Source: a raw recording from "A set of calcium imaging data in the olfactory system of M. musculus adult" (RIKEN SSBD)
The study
In vivo two-photon calcium imaging of the adult mouse olfactory system, from sensory neurons to mitral/tufted cells, comparing activity during nasal airflow and during odors at several dilutions.

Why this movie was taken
It is one trial of a concentration series that also includes ethyl hexanoate 1:300 and 1:100, amyl acetate and a no-odor blank. The mouse is alive and tracheotomized, with artificial sniffing, one cycle per 0.6 s (inferred). GCaMP3 (brighter when calcium rises) is in mitral/tufted cells, probably their dendrites in glomeruli (inferred). Odor and dilution are read from the file label 'Ehx900'. Both panels show the same 509 x 24 µm strip, 0.66 µm per pixel. Top: fluorescence, fixed contrast, gamma 0.8. Bottom: dF/F against the mean of 48-53 s; black no change, red +30%, yellow +80%, white +150% or more, blue -25%, cyan -50%. 207 frames, 0.106 s apart, each the mean of 3 scans, cover 48.0 to 69.8 s of a 73 s recording. Stimulus and breathing were not recorded; odor onset at about 55 s is inferred from other trials of the series. There is no motion or bleaching correction, so drift, focus change or bleaching can look like signal.

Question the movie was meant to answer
Does fluorescence along the strip change around the inferred odor time or with the sniff cycle, and if so where, when and in which direction?

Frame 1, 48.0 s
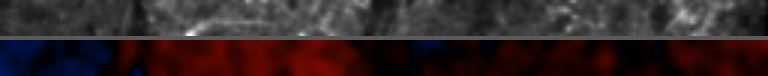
Mitral and tufted cells, the output neurons of the olfactory bulb, are being sampled here, probably through their dendritic tufts in glomeruli. In the mouse bulb, each glomerulus collects axons from sensory neurons carrying one receptor type. Those axons release glutamate onto the tufts, while periglomerular and short-axon cells provide inhibition. Depolarization and spiking admit calcium, which brightens GCaMP3. Airflow alone can also drive sensory neurons, partly through their mechanosensitivity, so output cells can be rhythmically active without odor. The trial asks whether dilute ethyl hexanoate, read as 1:900, adds to, suppresses or retimes that activity.

The system is now in its pre-odor state, about 7 s before the inferred onset. Textured neuropil forms patches separated by darker gaps, probably neighbouring glomeruli and the spaces or vessels between them. Calcium is already uneven: a patch roughly 140 µm wide sits modestly above its own 48-53 s average, the adjoining end of the strip lies slightly below, and the rest is near baseline or weakly raised. Neighbouring glomeruli caught at different sniff phases could produce this, as could spontaneous activity, but a single frame cannot exclude slow drift or focus change. Recurrence every 0.6 s would favour airflow-driven activity.

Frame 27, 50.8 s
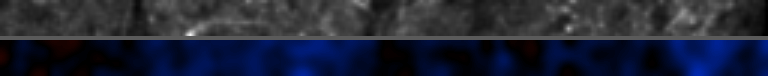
Before the inferred odor, mitral/tufted calcium already follows every sniff. The broad patch peaks 5-12% above its mean at 48.6, 49.2, 49.8 and 50.4 s and falls about 4-9% below it in between, with no lasting rise or fall. The 0.6 s return supports airflow-driven input over slow drift, although sniff phase was not recorded. In other mice, airflow-evoked spiking of sensory neurons is known to drive basal activity in glomeruli (PMC13116878).

Regions are not in step. The far end, beyond the puncta, swings most, about 10% either way, and leads; the patch follows by roughly 0.07 s, and the end region beside the patch peaks last, another 0.1-0.15 s later and with only about half the patch's swing. Glomeruli probably receive airflow-evoked excitation and local inhibition with different strength and timing. The bright curved process, probably a dendrite, stays in place, arguing against large lateral motion but not breathing-locked focus shifts. GCaMP3's slow decay would blunt faster modulation, so small swings need not mean weak spiking.

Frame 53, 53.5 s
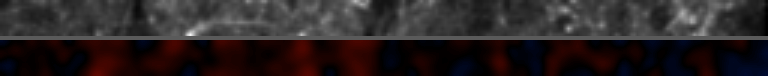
Mitral/tufted calcium keeps rising and falling with the sniff cycle, and each region holds its own phase. The broad patch is high at 51.0, 51.6, 52.2, 52.9 and 53.4 s and low midway between, so its rhythm is the full 0.6 s cycle with no slower alternation.

The end region beside this patch follows it: its highs at 51.2, 51.7, 52.3 and 53.0 s come about 0.1-0.15 s after the patch's, when the patch is already falling, and the dark gap separates the two. They are probably separate glomeruli. The far end leads both, peaking at 51.0, 51.5, 52.1 and 52.8 s. Different airflow sensitivity and local inhibition could set these offsets. The dendrite and puncta dim and brighten in place, excluding large sideways motion, but breathing-locked focus change in tilted tissue could mimic part of this.

The swings stay modest, about 5-10%, and reversible, with no sustained change before the inferred odor.

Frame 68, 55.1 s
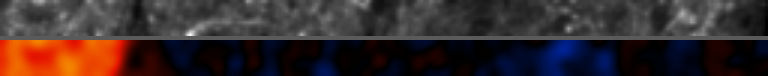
Mitral/tufted dendrites in the end region have begun a strong calcium response, probably as ethyl hexanoate reaches the sensory neurons feeding that glomerulus. GCaMP3 there goes from slightly raised at 54.8-55.0 s, still within its earlier swings, to about 40% above baseline at 55.1 s. That is a rise within a single 0.1 s frame, at the inferred odor onset. It fills the region and stops at the dark gap, as expected if one receptor type's axons release glutamate onto a shared set of tufts. The adjoining patch stays near baseline and structures hold position, so a focus shift is unlikely.

Just beforehand, the broad patch is low at 53.7 and 54.3 s and high at 54.0 and 54.6 s, keeping the 0.6 s rhythm, with the end region trailing it by about a quarter cycle. The distant puncta dip to 4-6% below baseline at 55.0-55.1 s, just beyond their usual troughs; this could be the first sign of inhibition, but one dip cannot show it.

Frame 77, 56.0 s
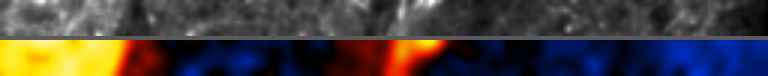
Mitral/tufted cells in the end region are building their response over successive sniffs. GCaMP3 reaches about 100% above baseline at 55.3 s, sags to about 90% by 55.5 s, climbs again to about 125% at 55.8 s, then eases to about 90% by 56.0 s. Two steps about one cycle apart suggest that each inhalation renews receptor input before the indicator's slow signal has decayed.

A second, smaller response starts by 55.4 s in oblique processes at the gap beyond the broad patch, about 180 µm away, and its core reaches some 60-80% by 56.0 s. The quiet patch between them argues against spread through tissue. More likely these are dendrites of another glomerulus largely outside the strip, recruited later through weaker input or early inhibition.

The puncta-rich region meanwhile stays 4-8% below baseline through a whole sniff and more, a small suppression that the series' no-odor trial does not show. The far end still swings with the sniff but lower than before, from about 15% below baseline up to baseline only. Lateral inhibition or reduced glutamate release could cause either.

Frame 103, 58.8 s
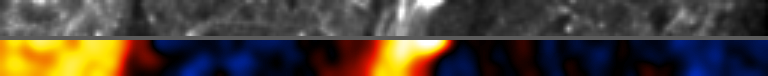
The two odor-linked mitral/tufted responses now diverge: the end region, already past its peak, adapts with every sniff while the processes beyond the broad patch keep strengthening. GCaMP3 in the end region peaks at about 113, 100, 88, 80 and 76% above baseline on successive sniffs from 56.4 to 58.8 s, with troughs falling from 87 to 51%. Receptor adaptation, presynaptic inhibition of axon terminals or periglomerular inhibition could cause this; successive odor inhalations are known to give adapting, facilitating or suppressive glutamate signals in different glomeruli (PMC8059884). The oblique processes show the facilitating kind, their core climbing from about 60-80% to about 150%. The opposite trends, with structures in place, argue against bleaching or a shared focus change.

Odor also shifts sniff timing. The end region, which peaked 0.2 s after the far end before odor, now trails it by only about 0.03 s, whereas the broad patch's lag grows from 0.07 to about 0.15 s or more. The patch divides too: its half nearer the end region sinks about 6% on average while the edge beside the oblique processes rises, partly perhaps through their scattered light.

Puncta and far end stay suppressed, averaging 6% and 12% below baseline. No far-end peak regains baseline, though a no-odor trial also dips 3% here, so slow drift may contribute.

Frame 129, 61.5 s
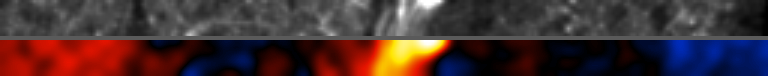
Mitral/tufted cells in the end region are winding down while still following the sniff. Three inferred cycles apart, GCaMP3 there drops from about 75% above baseline at 58.8 s to 53% at 60.6 s, and from about 45% at 59.7 s to 23% at 61.5 s. Matching sniff phase this way shows a real decline beneath the rhythm. Adaptation, inhibition or fading odor could each explain it, since odor offset was not recorded.

The oblique processes reach their maximum only at about 60.1 s, five seconds after odor onset, then ease by roughly a quarter by 61.5 s, their core still 120-150% above baseline. This slower course suggests longer-lasting drive or weaker inhibition, perhaps with some indicator lag; structures hold position, so shared bleaching or a focus change is unlikely.

Suppression elsewhere is lifting. Far-end sniff peaks climb from 7% below baseline at 58.8 s to 4% above at 61.1 s, and the puncta-rich region rises above baseline on successive sniffs from 60.1 s, to about 7% at 60.6-61.2 s. Weakening lateral inhibition as the end region declines is one explanation. The broad patch keeps its rhythm, high at 58.4-59.0, 59.6 and 60.2 s, but now trails the far end by about 0.23 s, over a third of a cycle.

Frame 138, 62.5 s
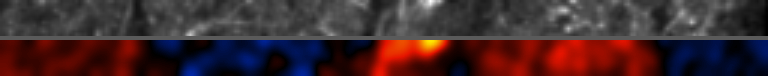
Both odor-linked groups of mitral/tufted dendrites are now losing their drive together, probably because odor input is ending, although its offset was not recorded. GCaMP3 in the end region still rebounds to about 40-45% above baseline at 61.8-61.9 s, but one inferred sniff later, at 62.4 s, it reaches only 15%. The oblique processes, which had outlasted it, fall stepwise through the whole second, their core going from about 120-150% to about 55-80% by 62.5 s. Calcium clearance and slow indicator decay would shape this fall, and fading excitation and persisting inhibition could both contribute.

Meanwhile the puncta-rich region strengthens, from about 10% at 61.9 s, through a trough near 3% at 62.1-62.2 s, to about 17% at 62.4-62.5 s with its brightest spots near 30%. The 0.6 s spacing points to sniff-driven input, enlarging a rise that had already begun before these responses collapsed, so gradual release from lateral inhibition fits better than a pure response to odor ending. The broad patch does the reverse: it peaks 10% above baseline at 61.9 s, but its next sniff peak, at 62.4 s, does not clear baseline. Structures stay put, so a uniform focus shift or bleaching is unlikely.

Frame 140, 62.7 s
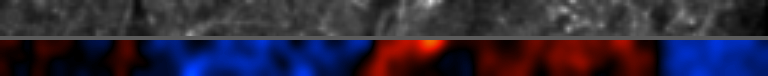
Mitral/tufted calcium falls across the whole strip within 0.2 s, probably the falling phase of a sniff superimposed on the end of the odor response. In the end region, GCaMP3 drops from about 10% above baseline to near baseline. The brightest spot of the oblique processes falls from about 80% to 50%, and the puncta-rich region weakens from about 18% to 10%. With little new glutamate input, calcium clearance could produce such declines, slowed by the indicator.

The broad patch and far end go further, from slightly below baseline to about 11% and 16% below. Since the far end was also low at 59.7 s, five inferred cycles earlier, sniff phase may explain much of this. For the patch, whose last sniff peak failed to clear baseline, post-odor suppression could deepen the fall. Unlike earlier out-of-phase swings, this shared decline cannot exclude a small focus shift, although structures stay in place. The puncta-rich region is in its sniff trough, yet stays above baseline, so its strengthening is not over.

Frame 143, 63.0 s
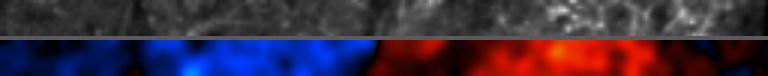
Mitral/tufted cells in the puncta-rich region are strengthening their activity with each sniff as the odor-driven groups run down. After the 62.7 s trough, GCaMP3 there climbs to about 28% above baseline by 63.0 s, with spots near 50%, the third and largest peak at roughly 0.6 s spacing. Release from lateral inhibition, or a delayed response to odor ending, could make each inhalation more effective; neither is established.

The broad patch instead sinks to about 18% below baseline. It has now stayed low through the moment its next sniff peak was due, so sniff phase alone explains this poorly. Inhibition outlasting the odor is plausible, but so is a loss of receptor drive: in another imaging study, suppressed calcium in mitral/tufted cells was nearly always matched by suppressed glutamate input (PMC8059884). The end region slips to about 7% below baseline, and the brightest oblique process falls from about 50% to 25-30%. The far end recovers to just above baseline by 62.9 s, as expected for sniff rhythm.

These opposite changes, with structures in place, weaken the shared focus-shift explanation, though tilted tissue could still contribute.

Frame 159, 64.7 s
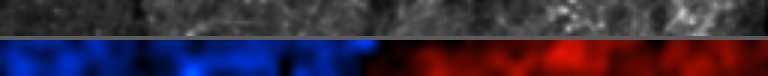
Sniff-driven activity now dominates one half of the strip while the other stays suppressed after the odor-linked response. Far-end mitral/tufted dendrites swing above baseline at 63.6, 64.2 and 64.7 s and below it at 63.3, 63.9 and 64.5 s, as expected for a 0.6 s airflow rhythm. The puncta-rich region follows just behind, but its mean peaks shrink from about 32% at 63.6 s to 25% at 64.2 s and 16% at 64.7 s, so its enhancement is transient and fading.

The broad patch remains about 16-21% below baseline for nearly three sniffs, easing to 12% by 64.7 s, and the end region sinks to about 13% below. Their rhythm nearly vanishes: the patch's swing shrinks to about a sixth of its pre-odor size. A steady fall without sniff peaks suggests that airflow-driven excitation itself fails or is blocked, through adapted receptors that answer airflow weakly or persistent inhibition. The oblique processes settle close to baseline.

Opposite changes in the two halves exclude uniform bleaching, and a no-odor trial shows no such fall at this time, making slow focus drift an unlikely main cause.

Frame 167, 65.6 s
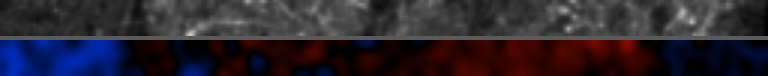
Mitral/tufted cells in the broad patch are regaining sniff-driven activity, while those in the neighbouring end region stay suppressed. GCaMP3 in the patch eases to about 6% below baseline at 64.8 s, returns to roughly 13% below by 65.1-65.2 s, then reaches about 6% above at 65.5 s and slips toward baseline by 65.6 s. The 64.8 and 65.5 s highs match the patch's pre-odor phase within sampling, so inhalation probably recruits it again as inhibition fades or receptors recover. One strong cycle cannot show full recovery.

This rebound, shared by the curved dendrite, stops at the dark gap; the end region remains about 13% down, suggesting glomerulus-specific recovery. Structures hold position and the change is abrupt, weakening slow focus drift as the cause of the patch's suppression, though not of the end region's.

The far end keeps its rhythm, low at 65.0-65.1 s, about 13% up at 65.2-65.4 s and falling again by 65.6 s. The puncta-rich region fades to below 10% above baseline, confirming that its enhancement was transient.

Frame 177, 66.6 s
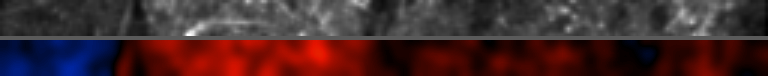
Mitral/tufted cells in the broad patch have regained sniff-driven activity, answering successive inhalations more strongly. GCaMP3 there peaks at 66.1 s about 11% above baseline and at 66.6 s about 19%, after the 6% high at 65.5 s, so it now exceeds most of its pre-odor peaks of 5-12%. The 66.6 s high comes 20 inferred cycles after the pre-odor high at 54.6 s, so the patch is back near its original sniff phase. The troughs climb as well, from 13% below baseline at 65.1 s to 8% at 65.8 s and 4% at 66.4 s. Fading inhibition, recovering receptor responses or rebound excitability could explain this growth, and some calcium carried over between sniffs may add to it.

The far end peaks at 65.9 s, just before the patch, dips at 66.3 s and recovers by 66.4 s, so it still leads, as expected if airflow input or local inhibition differs between glomeruli. The puncta-rich region is close to baseline.

The end region stays 10-14% down, easing to 8% only at 66.6 s. Its suppression persists beside a fully rhythmic neighbour, favouring a local cause, though slow focus drift there remains possible.

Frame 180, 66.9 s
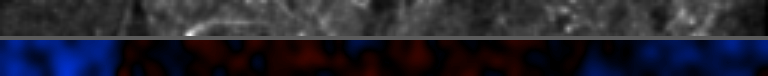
Mitral/tufted cells are now in the falling phase of one sniff, and glomeruli drop out in sequence. Far-end GCaMP3 goes from about 8% above baseline at 66.6 s to near baseline at 66.7 s and 8% below by 66.8 s. The puncta-rich region follows, and the broad patch last, falling from about 19% above baseline to 2% by 66.9 s, mostly after 66.7 s. Calcium clearance after each inhalation's glutamate release ends probably sets this fall, perhaps hastened by local inhibition. The patch's trough is again shallower than the one before, about 2% above baseline where 66.4 s was 4% below, so its mean activity is still rising along with its sniff response.

The stagger of about 0.1 s, with structures in place, fits different input timing or inhibition better than one shared focus shift, though breathing-locked tilt could mimic it.

The end region slips back to about 11% below baseline, so its slight easing at 66.6 s was not recovery. It may be a weak sniff response, but one dip cannot show that.

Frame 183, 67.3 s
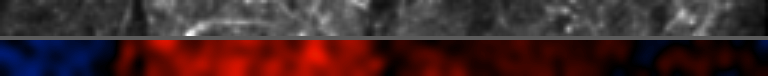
Mitral/tufted cells are answering the next inhalation, and the glomeruli are recruited in the same order in which they fell silent. Far-end GCaMP3 jumps from about 6% below baseline at 66.9 s to 10% above at 67.0-67.2 s, then is back near baseline by 67.3 s. The broad patch is still near baseline at 67.0 s, but reaches about 15% above by 67.2 s and 18% by 67.3 s, roughly one sniff after its 66.6 s peak. Different receptor latency or early local inhibition could set this lag of about 0.1 s. The opposite changes from 67.2 to 67.3 s, with dendrites in place, weaken a shared focus shift. The patch's peak no longer grows, so its recovery may be levelling off.

The end region eases from about 12% to 6% below baseline by 67.3 s, one cycle after its 66.6 s easing. This strengthens the case for a weak returning sniff response. Before odor it peaked about 0.13 s after the patch, yet now it rises with it, so its timing may have changed, or scattered light from the patch or a small focus change may contribute.

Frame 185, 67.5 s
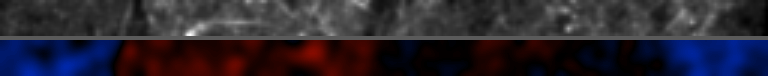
Mitral/tufted cells are again falling quiet between inhalations, with the far end leading as in the previous sniff. Far-end GCaMP3 goes from about 3% above baseline at 67.3 s to 5% below at 67.4 s and 11% below at 67.5 s, roughly one cycle after its 66.8-66.9 s trough. The puncta-rich region returns to about baseline, while the broad patch declines from 18% to about 6% above it and is still lagging. The repeated order supports a stable timing difference between glomeruli, probably set by receptor input and local inhibition, though breathing-locked tilt would also repeat.

The end region slips back from about 6% to 9% below baseline. This second small rise and fall in step with the patch makes a sniff-locked signal likelier, but not its source: a thin process on the end-region side of the dark gap follows the patch, so patch dendrites or scattered light may reach across. The region's mean level has not recovered.

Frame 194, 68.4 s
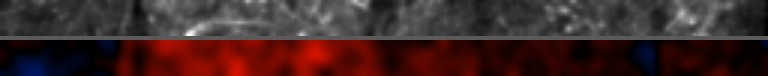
Mitral/tufted cells have settled into a steady sniff-driven rhythm along most of the strip, and the suppressed end region is beginning to join it. Far-end GCaMP3 is about 9% up at 67.7 s, 12% below baseline by 68.1 s, and 10% up again at 68.3 s. The broad patch follows, reaching about 17% above baseline at 67.8-67.9 s, nearing baseline at 68.1-68.2 s and returning to 16% by 68.4 s. Its peaks are no longer growing, so recovery has levelled off, but not at the old level: both peaks and troughs lie above their pre-odor values, and its lag behind the far end is about 0.12 s, against 0.07 s before odor. The odor thus seems to have left the patch more responsive and slightly later.

The end region eases to 5% below baseline at 67.8-67.9 s, drops to about 11% below at 68.1-68.2 s, then comes within 1% of baseline at 68.4 s, including areas away from the gap. Because the patch's two peaks are similar, scattered light explains this larger rise poorly; fading inhibition or receptor recovery is likelier. Its troughs remain low, however, and its peaks now coincide with the patch's, not following them as before odor, so focus motion remains possible.

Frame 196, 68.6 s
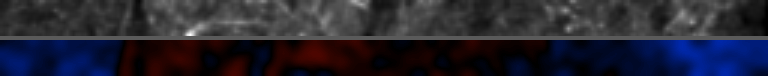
Mitral/tufted cells are in the falling phase of another sniff, and the far end again leads. GCaMP3 there goes from about 4% above baseline at 68.4 s to 4% below at 68.5 s and 12% below by 68.6 s, one inferred cycle after its 68.1 s trough. The puncta-rich region slips just under baseline, while the broad patch falls from about 16% to 3% above it. Calcium clearance as inhalation-driven glutamate release wanes probably explains this, with glomerulus-specific input or inhibition setting the lag.

The end region, within 1% of baseline at 68.4 s, returns to about 7% below. Its sniff peaks have been climbing since 67.3 s, from 6% to 1% below baseline, while its troughs stayed near 11% below until 68.2 s, so phasic drive may be returning ahead of its resting activity. The thin process beside the gap stays slightly raised with the patch, supporting a patch-related signal there. Structures hold position, but a decline shared along the strip cannot exclude breathing-locked focus change.

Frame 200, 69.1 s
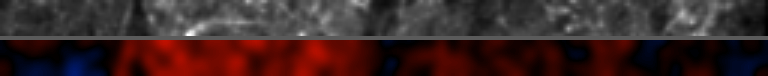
Mitral and tufted cells complete another sniff, and inhalation recruits their glomeruli in a graded order. Far-end GCaMP3 climbs from about 7% below baseline at 68.7 s to 8% above by 68.8 s, and neuropil just past the oblique processes rises with it, from 2% to 8%, around a mean that has stayed about 5% up since the odor-linked response ended. The patch is still at baseline then, but jumps to about 13% at 69.0 s and 15% at 69.1 s, as the far end falls back. This again fits different receptor latency or early inhibition between glomeruli better than one shared focus shift, with structures in place. The patch's dip to 4% below baseline and unchanged peak indicate a stable rhythm without calcium build-up.

The end region stays 8-9% down through 68.8 s, then comes close to baseline by 69.0 s, with small areas just above it. Its peak matches that at 68.4 s, and its trough is now shallower than the 11% of the two sniffs before. Phasic drive has probably returned, and mean activity is starting to follow. Breathing-locked focus motion remains possible there.

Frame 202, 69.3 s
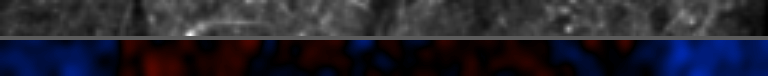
Mitral/tufted cells are again falling quiet after an inhalation, and the far end leads for another cycle. GCaMP3 there goes from near baseline at 69.1 s to about 5% below at 69.2 s and 11% below by 69.3 s, roughly one sniff after its 68.6 s trough, while its bright processes dim in place. The broad patch declines from 15% above baseline to about 2%, its two halves falling nearly together, so they probably share one source of airflow drive at this stage.

Neuropil between the patch and the puncta falls less, from about 7% to 2% above baseline, while the far end drops well below. This weakens a uniform focus shift, though breathing-locked tilt remains possible.

The end region slips from 1% below baseline to about 6% below, a shallower fall than in earlier sniffs, when it sank to 9-12% below. Its sniff response has returned and its mean activity is edging up, so post-odor recovery there is under way but incomplete.

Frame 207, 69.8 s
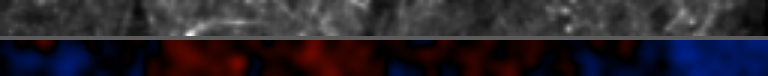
Mitral/tufted cells go through one more full sniff as the movie ends, with the same order of recruitment. GCaMP3 in the far end climbs from 11% below baseline at 69.3 s to 10% above by 69.5 s, when neuropil beyond the oblique processes is also raised. The broad patch, about 3% below baseline at 69.4 s, peaks later at 14% at 69.6 s and is still 5% up at 69.8 s, when the far end is back in its trough. Both halves of the patch rise and fall together.

The end region rises from about 7% below baseline to baseline itself at 69.6-69.7 s, then slips to 4% below. The glomerulus with the strongest odor-linked response thus follows inhalation again. Its mean has climbed from about 13% below baseline near 65 s to about 3-4% below in this last sniff, so recovery is nearly complete some 8 s after the response waned. Fading inhibition or recovery from receptor adaptation is likely, and continuous bleaching would not reverse in this way.

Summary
Mitral/tufted cells, whose dendrites probably gather receptor-specific input in glomeruli, show calcium swings every 0.6 s before the inferred odor. The far end leads, the broad patch follows by about 0.07 s and the end region by about 0.2 s. Airflow-driven input is the likely cause.

At 55.1 s the end region's calcium rises abruptly, peaks at 55.8 s about 125% above baseline, then shrinks with each sniff. Oblique processes about 180 µm away follow from 55.4 s but keep strengthening until about 60.1 s, their core reaching 150%, and fall after 61.4 s. Receptor adaptation or periglomerular inhibition could explain this divergence. Meanwhile the puncta-rich region is mildly suppressed, and sniff timing shifts: the end region advances and the patch is delayed.

From about 60.5 s the puncta recover, then rise to a 63.6 s peak of about 32%. As both odor-linked responses collapse, the patch sinks about 20% below baseline and loses its rhythm. It recovers from 65.5 s to sniff peaks of 15-20%, larger than before odor. The end region falls about 13% below baseline, then regains its rhythm and, by 69.8 s, most of its mean.

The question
Yes, with limits on cause. Fluorescence rises at the inferred odor time in the end region (55.1-62.5 s) and the oblique processes (55.4-62.7 s). It falls by about 6% in the puncta (55.0-59 s), and later in the patch (62.6-65.3 s) and end region (62.8 s onward), while the puncta rise (61.8-65 s). A no-odor trial shows none of these changes, and the 1:300 trial repeats them, with the patch's fall coming later; this, with structures in place, makes bleaching or focus drift unlikely. The far end's 10% sag (55-61 s) is less certain, since the blank also sags by 2-6%. Modulation at 0.6 s is present throughout in the far end, and in the patch except during its suppression. Odor and breathing were not recorded, so breathing-locked motion cannot be fully excluded.

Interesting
1. Odor changes when in the sniff each region is active. Relative to the far end, the end region moves from 0.2 s to 0.03 s behind, and the patch from 0.07 to 0.23 s, though the patch shows no strong mean response; the blank shows neither shift. Sniff phase could therefore carry odor information even where amplitude barely changes. Confidence is fairly high in the shift, low in the mechanism. Record airflow, image faster and add a calcium-insensitive reference fluorophore.

2. Neighbouring regions change oppositely after odor: puncta strengthen while the patch is suppressed. The puncta begin rising before the odor-linked responses collapse, so gradual release from lateral inhibition fits better than a pure offset response. The patch's fall may be lost glutamate drive more than inhibition, since suppressed calcium usually accompanied suppressed glutamate in another study (PMC8059884). Image glutamate and calcium together with recorded odor offset.

3. After odor the patch does not simply return: its sniff swing is about a third larger, its mean about 8% higher and its lag behind the far end about 0.05 s longer, while the end region's peaks now coincide with it. Odor may have reset the balance of excitation and inhibition. Confidence is moderate for the patch, low for the end region. Follow recovery for longer, across concentrations.

